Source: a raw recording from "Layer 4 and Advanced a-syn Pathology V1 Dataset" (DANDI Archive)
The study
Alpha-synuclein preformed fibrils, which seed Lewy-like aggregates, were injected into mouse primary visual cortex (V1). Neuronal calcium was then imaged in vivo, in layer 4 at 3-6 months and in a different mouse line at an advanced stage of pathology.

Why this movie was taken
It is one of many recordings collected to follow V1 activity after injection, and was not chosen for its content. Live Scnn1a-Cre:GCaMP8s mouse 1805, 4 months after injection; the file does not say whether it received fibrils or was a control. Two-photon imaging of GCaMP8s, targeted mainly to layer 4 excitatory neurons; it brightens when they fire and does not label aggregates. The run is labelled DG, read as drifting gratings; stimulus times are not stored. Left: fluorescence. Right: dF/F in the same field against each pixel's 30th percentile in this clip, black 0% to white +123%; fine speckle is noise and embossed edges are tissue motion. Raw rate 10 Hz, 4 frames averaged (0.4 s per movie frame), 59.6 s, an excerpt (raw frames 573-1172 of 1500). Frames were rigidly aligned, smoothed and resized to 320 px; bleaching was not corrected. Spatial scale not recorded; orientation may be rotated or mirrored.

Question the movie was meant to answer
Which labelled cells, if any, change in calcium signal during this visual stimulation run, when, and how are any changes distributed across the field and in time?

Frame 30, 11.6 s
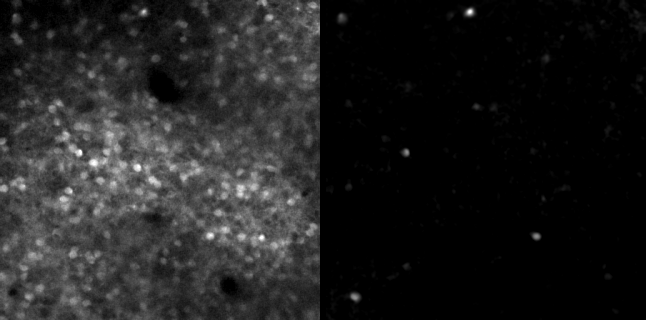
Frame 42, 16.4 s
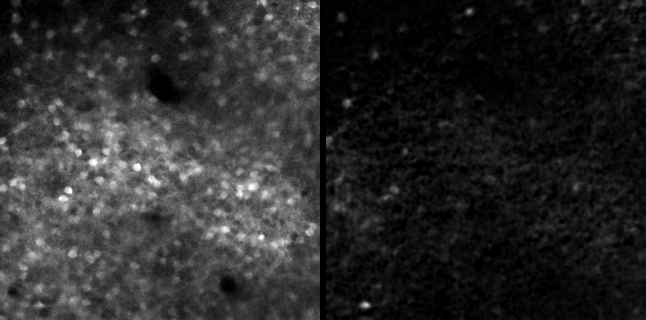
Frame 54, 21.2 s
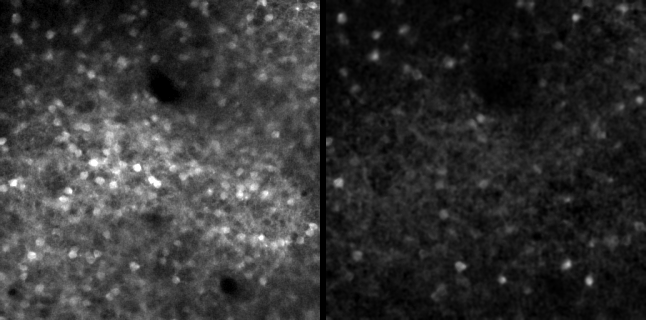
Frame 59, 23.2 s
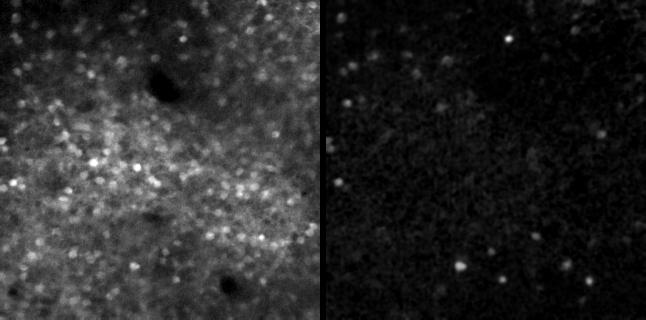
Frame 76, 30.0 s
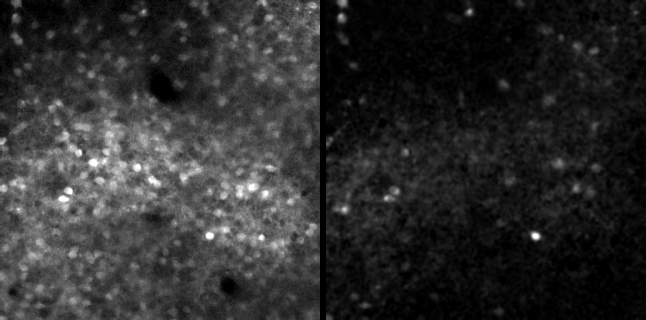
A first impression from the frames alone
The same widely scattered layer 4 ensemble appears to fire repeatedly, not a new set each time. The notes treat these as separate events with mostly new cells. Matching positions across frames suggests otherwise. The isolated band soma, the upper pair member, the band-edge soma and marginal somata active at about 11.6-16.8 s sit at the same places as those active at about 28.8-32.0 s. Part of the set is back at 51-52.4 s (band-edge and marginal somata). The upper pair member and one marginal soma then surge together at 54.4-56.0 s. The cells are far apart, so spillover cannot link them. Inference: they share orientation or direction tuning and a grating recurred, or they form a spontaneously reactivating assembly. The incomplete later returns might reflect opposite directions or unreliable recruitment.

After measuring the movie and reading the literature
Some scattered visual cortex cells fire again together
In one mouse's visual cortex, all nine cells that were lit in one short spell were lit again about 16 seconds later, and four of the nine at each of two later moments, although most cells lit at each return were different ones and the cause could not be tested.

What cannot be settled comes first. Grating times, behaviour and injection status are not stored, so the cause of this recurrence is untested and nothing here speaks to synuclein pathology.

What is seen is cell identity. Layer 4 somata that lit together at 11-17 s lit together again at 28-32 s: 9 of 9, where 1.3 would be expected. They sit at the same coordinates within about 2 pixels, and six of them have a median separation of 155 pixels, so glow from one cell cannot explain the rest. The later returns are partial: 4 of 9 at 51-52 s, over blurred frames, and 4 of 9 at 54-56 s.

The reader's wording is too strong. The nine were a minority of the 28, 21 and 27 cells active at those returns, and another pair of epochs shares cells as well (19 against 10.5 expected). So a recurring core sits among mostly new cells. Nor is it synchronous: one subgroup leads and a second follows in both full bouts, and mainly the second returns last. Order agrees between bouts 1 and 2 (rho 0.68, 65 cells), less well with bout 3, and not significantly for bouts 1 and 3 if peak times are used.

Lateral motion is unrelated, and the changes are positive and soma-shaped. Depth motion is not excluded: background texture recurs with the cells (r=0.78), and a vessel-area proxy dips during bout 2. Averaging four raw frames could not create these returns, but the 60 s excerpt limits how many can be counted.

A recurring grating is my leading guess, at about 50%. Global fluorescence has a 4.0 s rhythm, strongest of all periods in 3 of 5 grating runs, second in this one, weak in the fifth and absent in the one spontaneous run. Three late cells step up in the same slots at 28 and 52 s. Against this, only 2 of 9 named cells carry a clear 4 s line, the 28 and 52 s slots are not among the most similar population-wide, and slot similarity is positive in the spontaneous run too, as is onset timing. A recurring internal or arousal state remains at about 30%.

Recurring ensembles in V1 layer 2/3, at rest and under gratings, are known (PMC8376248). What is left here is one layer 4 example with a staggered order. No paper on this dataset was found. It is modest and expected, worth one check against a stimulus log.

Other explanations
1. Recurring internal assembly or slow arousal/behaviour state, about 30%. For: responses last 4-10 s, lags are unequal (about 14-18, then 24 s), 7 of 9 named cells lack a 4 s line, recurrence beats its null in the spontaneous run. Against: 4 s rhythm in global signal of grating runs. Behaviour not recorded.

2. Depth motion, about 12%. For: texture outside the cell mask recurs with the cells (r=0.78; 69% of pixels were masked, neuropil and dim cells remain); the vessel-area proxy dips at frames 76-79, inside bout 2, and at 112 and 126-129; its correlation with the bouts was not tested. Against: sparse, positive soma-shaped changes (skew 4-8), derivative skew positive in 94% of cells, rises steeper than falls (median ratio 1.36), changing membership. Lateral shift, up to 0.5 px, is unrelated (r=0.03).

3. Chance or picking memorable dots, about 5%. Against: 9 of 9 return; later frames r=0.40. For: post hoc epochs and cells.

4. Fibril pathology: cannot be assessed; injection status unknown.

Processing: averaging 4 raw frames cannot make distant cells return 16 s apart, but it hides order below 0.4 s and could alias faster rhythms. The in-clip 30th-percentile baseline hides cells active most of the time. The excerpt shows 600 of 1500 raw frames, so counts of returns and lags depend on it. Rigid alignment leaves depth motion and blurred frames.

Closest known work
Nearest: PMC8376248 (passages opened). Awake mouse V1 layer 2/3; ensembles of coactive neurons, found by similarity of frame vectors, recur within sessions and over weeks, at rest and under gratings. Same: scattered cells coactivate repeatedly. Differs: layer 2/3, one orientation, known stimulus times, different mice. Left as new here: only one layer 4 example, with a staggered order over seconds.

PMC4338011 (passages opened): V1 correlations relate to distance and preferred direction. Same: similarly tuned cells covary. Differs: no ordered multi-second recurrence in the passages read.

PMC7092962 (passages opened): about 90% of layer 4 cells respond to gratings. Makes a grating explanation plausible; does not test recurring sets.

PMC10212951 (passages opened): stimulus-specific rank-order sequences in monkey V4/V1. Same: order repeats. Differs: species, sub-second scale, stimuli.

PMC8643497 (passages opened): alpha-synuclein fibril mice, somatosensory layer 2/3; hyperreactivity, higher correlations during whisking. Differs: area and layer; no recurring sets in the passages read.

PMC11710767 (opened): grating tuning in an Alzheimer model; methods relevance only.

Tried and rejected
- Diagonal-versus-antidiagonal score: discarded; biased null in main (null mean 0.29 above observed 0.16, p=1).
- Cell-wise shift nulls for population similarity: positive in 6 of 6 movies, spontaneous included; not specific.
- Onset-phase locking at 4.0 s: also high in the spontaneous movie.
- Codec cause of the 4 s rhythm: main shows no strong 10- or 12-frame sharpness cycle (0.018, 0.010) and no unchanged-pixel cycle; but sharpness does vary at 10 frames in other3 (0.096) and other2 (0.086, and 0.077 at 9), perhaps following brightness, untested.
- Lateral motion: unrelated.
- Masked-texture test for depth drift: came out against my reading (r=0.78) but cannot separate neuropil from depth.
- Same cells in other movies of this mouse: fields do not register.
- Fixed-period replay: lags not constant.
- Not run: alignment to gratings, spontaneous run of the same field, raw 10 Hz frames; data not available here.

